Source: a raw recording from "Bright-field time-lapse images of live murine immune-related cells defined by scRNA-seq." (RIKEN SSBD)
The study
The depositors filmed single live mouse cells in bright field, then isolated each with an automated cell picker and profiled it by single-cell RNA sequencing, which gave its type. One set covers three cell lines (T cell, leukemia, hematopoietic progenitor), the other primary blood CD4+ T, CD8+ T and B cells. No treatment, stimulus or control is recorded.

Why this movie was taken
It is one of many recordings pairing a cell's label-free appearance over time with its sequencing-defined type; it was not chosen for any event and may be uneventful. This cell was typed as hematopoietic progenitor line; the lines were apparently imaged as a mixture (inferred from the file name). Greyscale transmitted light, Nikon Ti2-E, 20x, one focal plane; brightness is optical contrast and depends on focus, not a reporter. 30 frames, 1 min apart, 0 to 29 min. The field is 32 x 32 µm, enlarged 4x to 0.08 µm per pixel, with fixed contrast and no frame averaging. The crop appears re-centred on the cell, so travel cannot be read. Medium, temperature and substrate are unknown.

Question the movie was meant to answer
What do the outline, size and internal texture of this cell look like over 29 min, and do they change?

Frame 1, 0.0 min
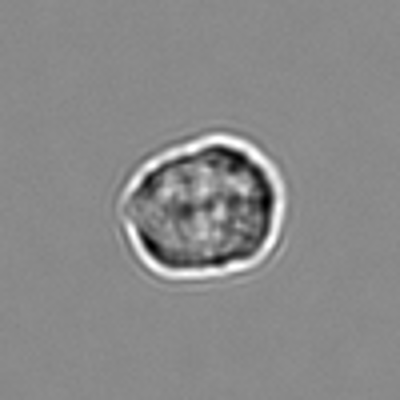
This is a single mouse hematopoietic progenitor-line cell, identified by sequencing after filming. Progenitors of this kind generally grow in suspension or loosely attached and have a large nucleus with a thin shell of cytoplasm. Beneath the membrane, a cortex of actin and myosin II sets the shape. Even tension rounds the cell, while local actin assembly or weakened membrane-cortex attachment pushes out protrusions or blebs. Organelle transport and cytoplasmic flow should keep the interior rearranging. With no stimulus recorded, the movie asks how much of this activity shows in outline, size and texture over half an hour.

The cell now looks intact and mildly polarised: it spans roughly 13 by 11 µm and has a blunt point on one side, with gently angular shoulders elsewhere, so cortical tension is probably not uniform. At the point, the refractile rim is thin and interrupted and the adjoining cytoplasm is smoother, which could mean a thin, organelle-poor protrusion or simply an edge out of the focal plane. The rest of the interior is mottled, consistent with organelles and nuclear structure overlapping in projection, but no nuclear border can be traced. The continuous rim elsewhere and absence of large blebs argue against overt death, though one frame cannot show whether the point is extending, retracting or static.

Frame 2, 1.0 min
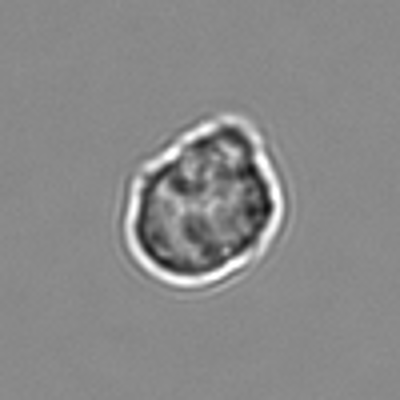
The progenitor has changed shape within a minute, so its cortex is probably remodelling rather than holding a fixed form. The blunt point has given way to a smoothly rounded margin, while a quarter-turn away the cell now carries a broad lobe, roughly 6 µm wide, making it pear-shaped and about 14 µm long. Its projected size is broadly similar, which fits redistribution of contents better than swelling.

The lobe is filled with coarse, mottled material, so organelles probably occupy it; a fresh bleb would usually look clear. Actomyosin contraction elsewhere could have squeezed cytoplasm into it, or local actin assembly pushed it out. The smoother, rounded region beyond its base may be the nucleus, with darker patches as possible nucleoli, but no border confirms this.

A loosely attached cell could also have rolled, carrying the old point to a new position. The different texture and breadth of the lobe make rotation alone less convincing, but one-minute sampling cannot exclude it.

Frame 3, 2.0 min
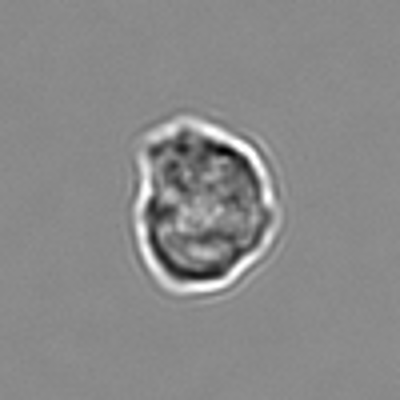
The progenitor has probably kept its protruding end for a second minute while the whole cell turned by about 40°, so this looks more like one lobe carried round than a new front opening elsewhere. Turning the outline back by that angle restores the pear shape of a minute ago, with the lobe where it stood. The end has changed meanwhile: it is now broad and angular, with a shallow concavity on one flank. Its corners and dark granules reaching almost to the edge fit actin-driven spreading or cytoplasm pushed there by contraction better than a clear, spherical bleb. The match is not exact, so withdrawal of one lobe and growth of its neighbour cannot be excluded. A second, much smaller point, about 1–2 µm, has appeared on the side.

The cell remains about 14 by 11.5 µm, so there is no sign of marked swelling or shrinkage. Coarse material still lies toward the protruding end, hinting at a retained front-back arrangement. At the opposite end, a dark arc has replaced the earlier dark patches, which weakens their reading as nucleoli; the arc could be a nuclear fold or edge. Tilt or a focus shift could also contribute.

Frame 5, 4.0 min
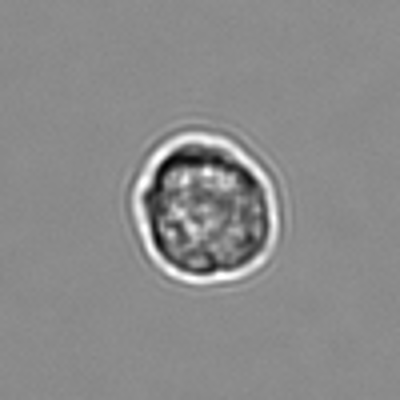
The progenitor has pulled in its protrusions and nearly rounded up, probably because cortical tension has evened out and overcome local protrusive forces. This happened in steps: by 3 min the small side point had gone and the angular end had become a blunter lobe with dark granules and a dark wedge at its base. By 4 min the lobe itself was gone, shortening the cell from about 14 to 12 µm while its width barely changed.

The smaller outline need not mean lost volume, since a flattened cell that rounds also becomes taller, and the rim is unbroken. Where the lobe was, a dark arc now lies beneath a thin, smooth crescent. This could be a shallow bleb lifted off its cortex, or simply the steeper side of a rounder cell. A small pocket at the opposite edge may be a membrane fold or vacuole. Coarse texture now fills most of the interior, weakening the earlier suggestion of a retained front-back arrangement, though tilt or focus could contribute.

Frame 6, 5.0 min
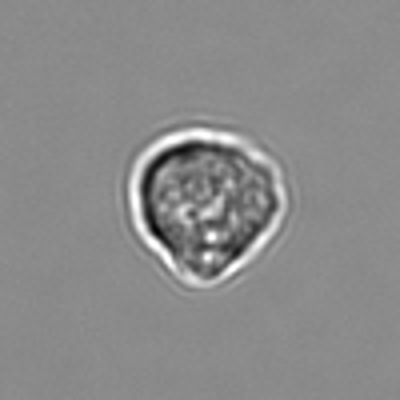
The progenitor's rounding was brief: its cortex has become uneven again, and a new protrusion has formed opposite the lobe it withdrew. The margin that held the small pocket at 4 min now tapers to a blunt tip with nearly straight flanks, and a second, lower corner has appeared on one side. Straight flanks suggest membrane drawn taut toward a locally pushed or anchored tip, probably by actin assembly, whereas pressure alone would tend to inflate a round, clear bleb. Two bright granules, possibly lipid droplets or vesicles, lie in and just behind the taper, so cytoplasm with organelles probably entered it.

On the opposite side, the smooth crescent is gone and the margin is evenly rounded. A shallow bleb could have been retracted, but a change in tilt would look similar. The pocket may have been an early fold of this protrusion, though rolling prevents certain matching. The cell spans about 12.5 µm in both directions, and its projected area has recovered by roughly 8% within a minute. That quick return supports rounding, rather than lost volume, as the reason the outline shrank at 4 min.

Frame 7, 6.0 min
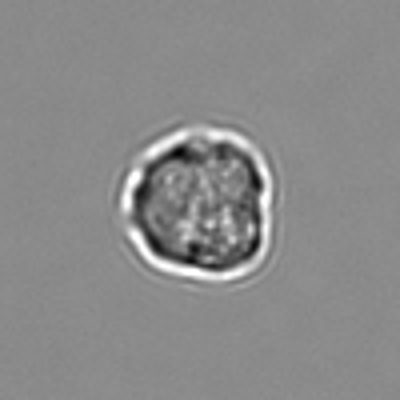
The progenitor has blunted its taper rather than withdrawn it outright, while the whole cell turned by about 40°. The margin where the tip pointed is now broad and gently curved, but turning the outline back by that angle brings a low, rounded corner into the tip's place and the second corner back beside it. The protrusion was therefore probably pulled in partway, by contraction or loss of actin support at the tip, and carried round as the cell pivoted or rolled. Its length has barely changed, at about 12.5 µm, so there is no sign of swelling or shrinkage.

The cortex has not become uniform: one flank is slightly indented, and the opposite side has low shoulders where the rim dims. A small pale pocket, about 1–2 µm, lies under the membrane well away from the blunted taper. It could be a fold, a vacuole or a shallow bleb, much like the pocket at 4 min.

Bright granules, now several smaller spots, still gather toward the blunted corner and so appear to have moved round with it, while the other side looks smoother. This modestly revives the idea of organelles on one side of a large nucleus, but no nuclear border is clear and focus could also have altered the view.

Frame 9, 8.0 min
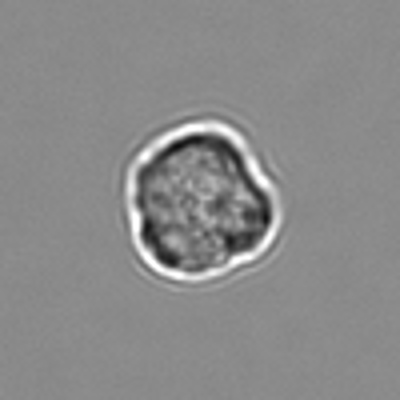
The progenitor has pushed out another protrusion, and this one behaves more like a bleb than the earlier ones. At 7 min the indentation on its flank had sharpened into a notch. Beside it, on the side that had tapered, a smooth, pale cap 1–2 µm deep lay outside a dark arc, with its outer rim almost lost. Cytosol probably entered first, lifting membrane away from the cortex, with the arc possibly marking the edge of the organelle-rich cytoplasm.

By 8 min the clear cap is gone, and a rounded lobe about 5 µm wide carries dark, granular material to its edge, flanked by shallow concavities. The cell turned by about 30° between these views, in the same sense as at 6 min; allowing for that, the lobe stands where the cap and notch stood. Organelles may therefore have followed the cytosol in as a new cortex formed, although tilt or focus could mimic this filling. In other cells a bleb expands for 10–30 s and is drawn back over 1–2 min (PMC4632591), so one-minute sampling could catch one bleb clear and then filling.

The pocket seen at 6 min has disappeared, arguing against a lasting vacuole there. Bright granules no longer cluster on one side, weakening the front-back arrangement again. The cell spans about 13 µm, with no clear swelling.

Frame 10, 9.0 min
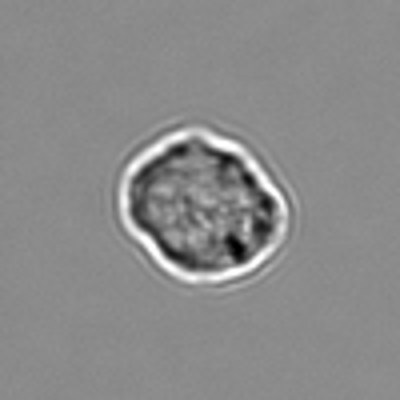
The progenitor is absorbing its lobe by broadening it rather than snapping it back, so the membrane there is probably again held by a cortex continuous with its neighbours. The interior keeps its orientation over this minute, so the lobe can be followed as the same structure on the same side. The concavity on one flank has filled out and the other is shallower. This weakly supports organelle-rich cytoplasm having stabilised it.

Meanwhile, a small pale point, about 1–2 µm wide, has risen from a previously smooth margin about a quarter-turn away. Clear cytosol may have entered a local weak spot in the cortex, or a small actin-driven tip may be starting. The dark band just inside the rim breaks there, but that band is an optical fringe of the cell edge and does not show the cortex itself.

The dark patch at the lobe's base has become a compact body, roughly 1.5 by 2 µm, beside the lost concavity. It could be a membrane fold left as the notch closed, a vacuole or clustered organelles; focus also affects its darkness. The cell spans about 13.5 µm, without clear swelling.

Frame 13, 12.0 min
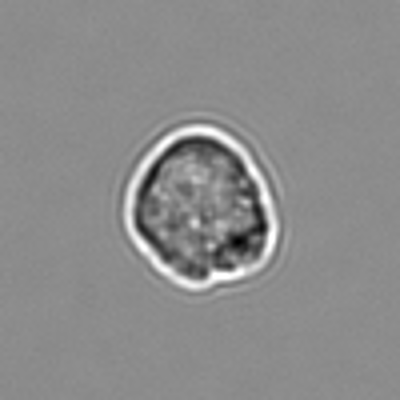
The progenitor has again absorbed its protrusions by broadening them, while organelles have stayed gathered on one side. By 10 min the small pale point had widened into a rounded shoulder, as a bleb regaining its cortex or an actin-driven tip spreading sideways would do. By 11 min it was part of a smooth dome. The granular lobe shrank to a low corner, leaving the cell egg-shaped and about 13 by 12 µm, without clear swelling.

The lobe's base remains mechanically uneven. Its rim was interrupted at 10 min, nearly continuous at 11 min, and sharply notched at 12 min, probably by a fold or local contraction between neighbouring patches of cortex. A one-sided notch is not evidence of division.

The compact dark body has broken into shifting patches, making clustered organelles likelier than a single vacuole. The cell hardly turned over these minutes, so the patches have stayed on one side of the cell and not merely on one side of the view. Their persistence beside the smoother interior, possibly the nucleus, strengthens the case for internal asymmetry, although no nuclear border is clear and focus may alter their contrast.

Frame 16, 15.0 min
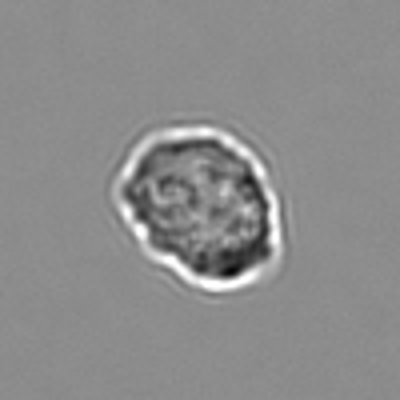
The progenitor has gone from one main deformation at a time to several small ones around its edge, so cortical tension has probably become patchy. The sharp notch softened by 13 min. By 14 min the margin was scalloped into several low corners, with a new dent on one flank where the dark band beneath the membrane broke. By 15 min both notch and dent are gone, so neither was a lasting furrow. The cell has instead lengthened to about 14 by 11.5 µm, with a small point at one end and a shallow concavity beside the other; this fits redistribution better than swelling.

The dark, granular cytoplasm stays at the end opposite the point, although its patches keep rearranging. Since it outlasts individual protrusions, internal polarity appears steadier than the cortex. The rim beside it is broad and dim, perhaps a thin protrusion or shallow bleb, or simply out of focus. A curved band about 3 µm across, newly visible behind the point, could be a nuclear fold, but one frame cannot establish that.

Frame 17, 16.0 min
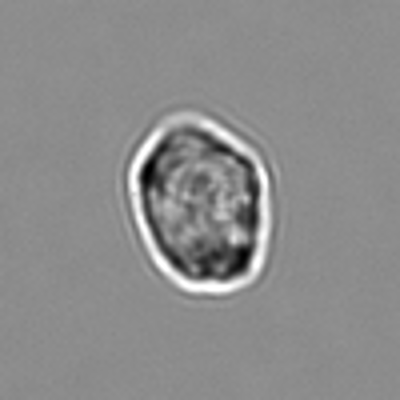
The progenitor has settled into one smooth elongated shape and begun to turn, its long axis swinging by about 20–30° in a minute. The small point and shallow concavity are gone. The cell now has long, nearly straight flanks, a blunt taper at one end and a slightly flattened opposite end, spanning about 14.5 by 11 µm, only slightly longer than a minute ago. Tension along the sides could be squeezing cytoplasm toward the taper, or actin assembly there could be stretching the flanks; rolling could also have changed the profile. There is no clear swelling.

The dark, granular cytoplasm still fills the end opposite the taper and has swung with the long axis, as expected if it belongs to one end of the cell. This further supports a persistent internal asymmetry. The broad, dim rim beside it has sharpened, so any thin protrusion or bleb there was brief, while a similar dim rim now caps the taper.

Curved bands lie behind the taper around a dark spot about 1.5 µm wide. They may be nuclear folds and a nucleolus, but the bands have rearranged since 15 min and no complete nuclear border appears.

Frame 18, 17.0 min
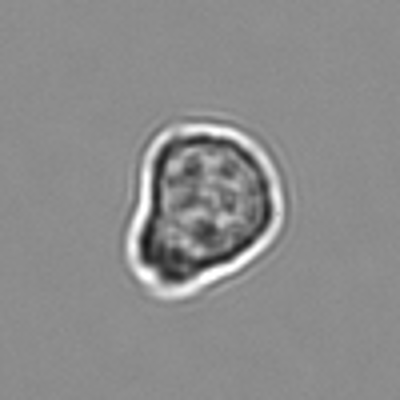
The progenitor has gathered into a round body with one organelle-rich lobe, and its long axis has swung by a further 40° or so in the same direction. The tapered end has collapsed into a smooth dome, while the granular end has narrowed into a lobe about 5–6 µm wide. A shallow concavity marks one side of its base and a nearly straight flank the other. Contraction around the body or base could have squeezed cytoplasm there; dark material reaching the edge argues against a fresh, clear bleb. The cell spans about 14.5 by 12 µm, without clear swelling.

The dark cytoplasm and the lobe now coincide and have moved round together, as in the uropod, the organelle-rich rear of many migrating blood cells; hematopoietic progenitors also polarise membrane proteins to a uropod when they migrate (PMC2794375). A turning cell would carry its rear round like this. That is only a guess here, since travel cannot be read, and a loosely attached cell could simply have pivoted or rolled.

The curved bands have given way to several dark spots about 1–2 µm wide, weakening the nuclear-fold reading. The spots could be nucleoli, condensed chromatin or overlying organelles, and focus affects which appear.

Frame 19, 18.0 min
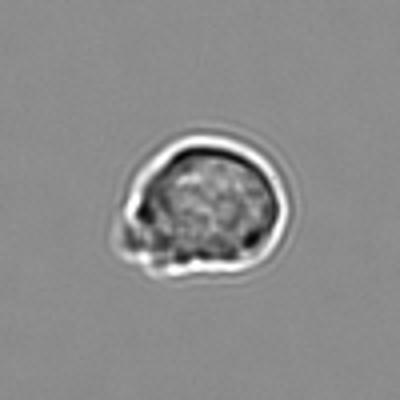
The progenitor has drawn most of its rounded lobe back into the body, leaving a small, ragged projection at its end, and has swung round by another 30–50°. The projection is about 2–3 µm wide, with a faint, broken rim and dark granules inside. Allowing for the turn, it sits where the lobe was, so it is probably a thin or folded remnant; a smooth pressure-driven bleb would look rounder and clearer. The adjoining side has flattened, giving a half-dome. Contraction along the flat margin could produce this shape, as could tilting of the cell.

Dark patches now line the flat margin as well as the projection, while the dome looks even. The organelle-rich cytoplasm may have spread along one side, keeping the asymmetry and the tentative uropod comparison alive, since the granular end has now been carried round for three minutes. At the far end of the flat margin, a pale pocket about 1 µm wide lies outside a dark body, perhaps a small bleb or fold.

The separate spots in the body have faded into finer mottling, weakening their reading as nucleoli, although focus could contribute. At about 14 by 11.5 µm, the cell shows no clear swelling.

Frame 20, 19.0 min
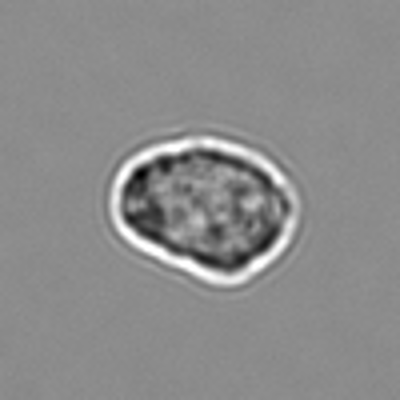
The progenitor has absorbed its ragged projection by broadening it, as it did with earlier lobes, and has stretched into an angular oval of about 15 by 11.5 µm. Its long axis has swung by a further 25–30°, bringing the turn since 15 min to well over a quarter-turn. The projection is replaced by a wide, rounded end with a continuous rim, so it was probably a passing fold or partly withdrawn lobe rather than a shed fragment or lasting tail. The slight lengthening fits redistribution or flattening; it does not establish swelling.

Dark granular patches still occupy this end, around a small pale gap. They have stayed with the same end of the cell through the turn, which supports a persistent asymmetry. The loss of a narrow tail weakens the uropod comparison, however.

The flat margin now runs obliquely to a blunt corner, and its separate dark patches are gone. At the end opposite the granules, a new tip about 1–2 µm wide has a dim rim and a pale sliver between dark arcs. Membrane may be lifting there as a small bleb, or an actin-driven tip may be starting; tilt could look similar. Coarser interior spots have returned, but still outline no nucleus.

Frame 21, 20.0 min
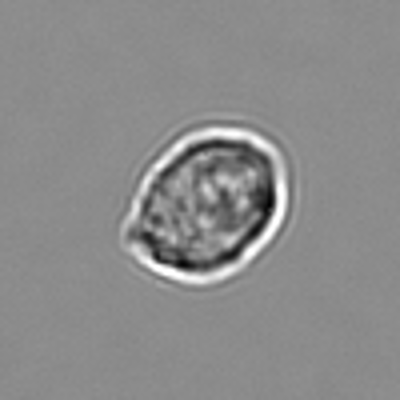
The progenitor has gathered into a smoother, more compact oval of about 14 by 11 µm, leaving one small nub, so contraction has probably drawn in most of its corners. Its long axis now lies about 40° back from the last position, so the steady turn of the previous four minutes has stopped or reversed. The broad granular end and the blunt corner are gone, and the tip opposite has become a rounded margin. That tip did not grow, whether it was a small bleb or an actin-driven point.

The nub is about 1–2 µm wide, with a dim, broken rim and dark material at its base, on the side that held the broad granular end. It could be a thin remnant of that end being withdrawn, or a new bleb at a local weak spot. It resembles the ragged projection at 18 min and points the same way, so that structure may have persisted out of view or re-formed; a changed tilt could explain either.

Dark patches line the margin beside the nub, but the opposite end is now dark too, weakening the case for persistent asymmetry. Coarse interior spots have rearranged without outlining a nucleus.

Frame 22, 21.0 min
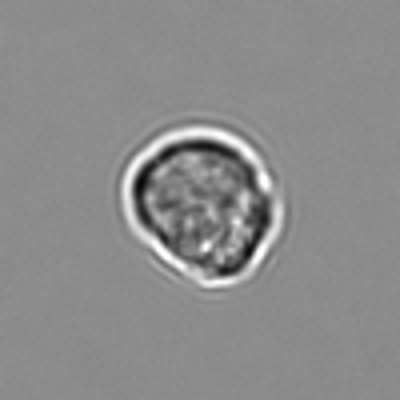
The progenitor has shortened into a rounder body, about 13 by 12 µm, with one broad, blunt bulge, so the compact oval of a minute ago did not last. Where the nub stood, the margin is now smooth. The outline fits that of a minute ago best if the cell has swung back by a further 70–90°, which would make the bulge the old nub-bearing end, broadened. The interior does not match well enough to confirm this, so withdrawal of the nub and growth of a new bulge remain equally possible.

Rim breaks mark both sides of the bulge: a step beside a bright spot, and a dim corner on the opposite flank. Cortical tension probably changes abruptly there, with cytoplasm pushed out between two tighter patches, while the rest forms a smooth dome. Two kinks around a shallow bulge are not a division furrow.

Bright and dark granules gather in the bulge, while the dome side looks finer. This partly restores the organelle asymmetry that weakened at 20 min, and fits contents moving into the bulge, or an organelle-rich end being carried round, better than a fresh, clear bleb. Tilt could also re-expose the same granules. No nuclear border appears, and there is no clear swelling.

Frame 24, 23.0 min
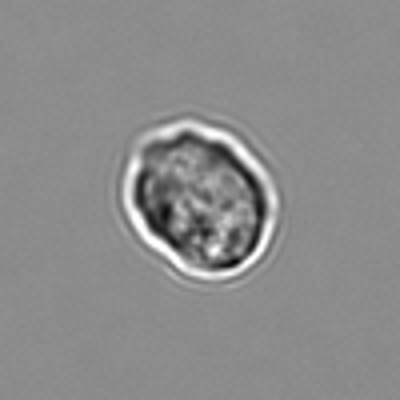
The progenitor has absorbed its broad bulge and moved its edge activity to the opposite end, while its organelle-rich cytoplasm has stayed put. By 22 min the steps beside the bulge had smoothed away, leaving an oval about 14 by 11 µm. A pale pocket 1–2 µm wide lay outside a dark arc at the granular end, as in a small bleb. By 23 min the pocket is gone and an even, rounded margin closes that end, so the cortex there probably re-formed or pulled the membrane back.

The far end has meanwhile become scalloped, with a low point and a dim shoulder. Its cortex may have loosened or been gathered into folds by uneven contraction; weak actin-driven protrusion is also possible.

A bright granule and its mottled surroundings remain near the former bulge throughout, and the rest of the interior and the outline keep their orientation too. The cell has therefore stopped turning for these two minutes, which makes the bleb and the scalloping real changes of the edge and supports internal asymmetry independent of edge shape. The cell is now about 13 by 11 µm, without clear swelling.

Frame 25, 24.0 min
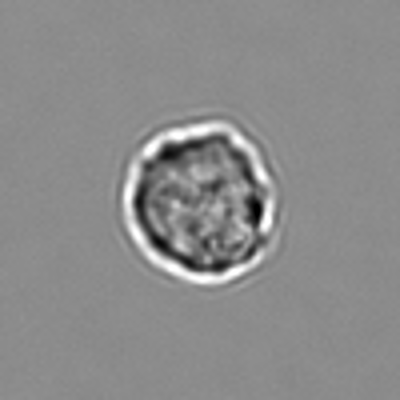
The progenitor has widened while its edge activity has spread to a flank that was smooth a minute ago, so it is less elongated but not smoothly rounded. Its span has gone from about 13 by 11 µm to 13 by 12 µm, without clear swelling. The shallow dent on one flank has filled out, and the dim shoulder at the scalloped end has regained its rim, but a distinct corner still stands at that end. Cortical tension is thus probably still uneven.

On the opposite flank, the rim now breaks at two places about 3 µm apart, with a dark body roughly 1 by 2 µm beneath the segment between them. A contracted patch or inward fold between two weak spots could produce this, as could small blebs starting at the gaps; tilt is also possible.

The bright granule near the former bulge is no longer distinct, leaving finer mottling, and the interior as a whole no longer matches the view of a minute ago. Cytoplasm has been stirred, or the cell has rolled or shifted in focus; any of these weakens the granule as a marker of stable internal asymmetry.

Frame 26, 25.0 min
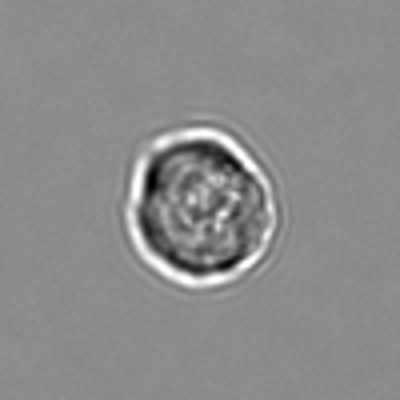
The progenitor has resealed the uneven flank into a shallow, blunt bulge, so two weak spots may have merged into one yielding patch of cortex. The rim there is continuous again but thin, and the dark body beneath it has gone, which fits a passing fold or contracted patch better than a lasting vacuole. A grey, finely mottled zone about 2–3 µm deep now lies under the bulge. Cytoplasm may have flowed in as the membrane yielded, or this edge may be thin and spreading, which would also weaken its optical fringe; tilt could look similar. The interior has changed too much since 24 min to prove that this is the same patch of membrane and not one rolled into view.

The neighbouring flank is straighter, as if pulled taut. On the far side, kinks bracket a short, straight stretch of rim over a dark patch, so local tension probably remains uneven there.

Bright granules have appeared near the centre, and curved bands partly follow the opposite margin. The bands could be nuclear folds or edge, but optical fringes from a rounded cell could add to them. At about 13 by 12 µm, the cell has kept its size.

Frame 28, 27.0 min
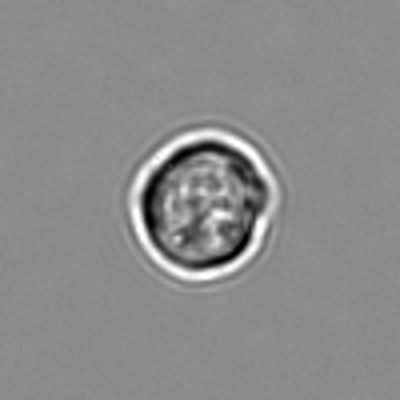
The progenitor has rounded most of its body, yet it has yielded once more on what appears to be the same flank, so that patch may be a recurring weak spot. By 26 min the thin-rimmed bulge had been pulled in, leaving a slightly angular oval about 13 by 11.5 µm, with a pale gap under the rim on the former bulge side. By 27 min the body is round, about 12 µm across, and a lobe roughly 3 µm wide and 1 µm high stands near that gap, with a dim rim and a sharp notch at one edge.

Rising tension elsewhere could have raised pressure and forced cytoplasm through the patch. Dark material within suggests that organelles followed or the cortex is re-forming, although actin-driven pushing remains possible. The one-sided notch is not a division furrow.

A bright granule near the centre holds a similar position from 26 to 27 min, arguing against extensive rolling between these two views. The curved bands faded, then partly returned parallel to another margin, weakening the nuclear-edge reading and favouring optical fringes. The projected area is about a tenth below its usual value, as it also was when the cell rounded at 4 min and then recovered, so the smaller outline need not mean volume loss.

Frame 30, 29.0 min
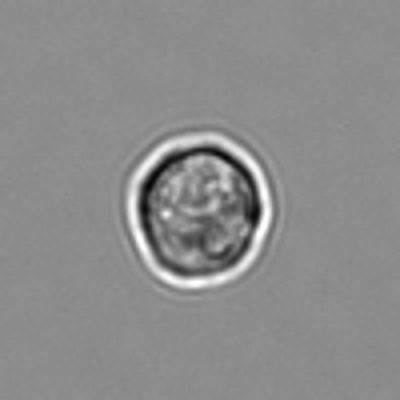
The progenitor has absorbed its lobe within a minute, so the yielding patch probably rebuilt its cortex instead of staying open. By 28 min the notch had gone and a continuous rim enclosed a rounded, slightly squared body about 11.5–12 µm across. By 29 min the cell is about 12.5 by 11.5 µm, with only a low corner and a slight flattening near the former lobe. Retraction within a minute or two is typical of a bleb (PMC4632591), though a small actin-driven lobe could go as quickly.

One peripheral bright granule, probably a vesicle or lipid droplet, has moved just over 2 µm along the margin, by roughly 40° around the cell, farther than the corner shifted. Internal transport, or partial rolling with some slippage of the contents, could explain this. A dark crescent near the opposite margin and a central curved band are new in this view; neither outlines a nucleus.

Over 29 min, then, the cell repeatedly changed outline and texture without clear swelling, fragmentation or division. Most protrusions lasted only minutes, and several were carried round as the whole cell turned. A stable front or rear was not established.

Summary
The progenitor behaves as a pressurised body enclosed by an actin-myosin cortex whose local strength probably keeps changing, and it also turns as a whole. Protrusions probably arise where the cortex yields or actin pushes, and are lost as tension evens out. The cell began with one blunt point (0 min), formed a granular lobe (1–3 min), nearly rounded (4 min), then extended an opposite taper (5 min) that was blunted as the cell turned by about 40° (6 min). A clear cap at 7 min was followed, after a turn of about 30°, by a granular lobe at the same site at 8 min, consistent with a bleb filling with organelles. The lobe broadened away by 12 min. Several small deformations followed (14 min), then elongation (15–16 min). From 15 to 19 min the long axis swung round by roughly 100–140°, carrying the organelle-rich end with it as a lobe (17 min), a ragged projection (18 min) and a broad end (19 min). The axis then swung back (20 min, perhaps also 21 min). A small bleb and scallops appeared at 22–24 min while the cell barely turned until 23 min, and a last distinct lobe stood out at 27 min. By 28–29 min the cell was rounder, with a continuous rim. Bleb versus actin-driven mechanisms remain inferred, as does whether turning was active crawling, pivoting or passive rolling.

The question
The movie answers this partly: clearly for outline, reasonably for projected size, and weakly for internal structure. The outline changed between most minutes, from pointed (0 min) and indented (6 min) to elongated (16 min), bulged (21 min) and nearly round (29 min); part of that change is whole-cell turning. The cell spanned about 11–15 µm, without obvious swelling. Its projected area varied by only about 5% and ended about a tenth lower. It was smallest when the cell was roundest, at 4 min as well as at 27–29 min, and it recovered after 4 min, so rounding is the simplest explanation; height and volume are unmeasured. The texture stayed mottled while granules, dark patches and curved bands rearranged; no complete nuclear border appeared. The dark band about 1 µm inside the rim is an optical fringe that follows edge slope and focus, and the cortex, about 0.2 µm thick (PMC8263306), is not resolved, so nothing here reports cortical tension directly. One focal plane cannot separate organelle movement from tilt, rolling or defocus. No division or fragmentation occurred.

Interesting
1. Clear cytoplasm may enter a protrusion before organelles do. The pale cap at 7 min and granular lobe at 8 min occupy the same site once the cell's turn is allowed for, suggesting a bleb that fills and rebuilds its cortex. The timing fits other cells, where blebs expand in 10–30 s and retract over 1–2 min (PMC4632591). Confidence is low to moderate, from one clear sequence. Imaging membrane and F-actin every few seconds, with and without myosin inhibition, would test it.

2. Organelles may keep a polarity that outlasts individual protrusions. Dark granular material stayed on one side while the cell hardly turned (9–14 min), then appeared to move round with the long axis (15–19 min), which is what an end of the cell would do. The pattern weakened at 20 and 24 min and is not evident at 29 min, so confidence is moderate up to 19 min and low afterwards. Three-dimensional imaging of nucleus, centrosome and mitochondria, with uncropped frames to show travel, would separate a migrating rear from rolling.

3. One flank may have a recurrently weak cortex. It lost rim continuity at 24 min, bulged at 25 min and formed a lobe at 27 min, before the cell became rounder. Confidence is low, because the interior changed too much from 23 to 26 min to prove that the same patch was seen. Tracking F-actin and ezrin with a surface landmark would show whether the same patch fails, and longer filming whether rounding lasts.

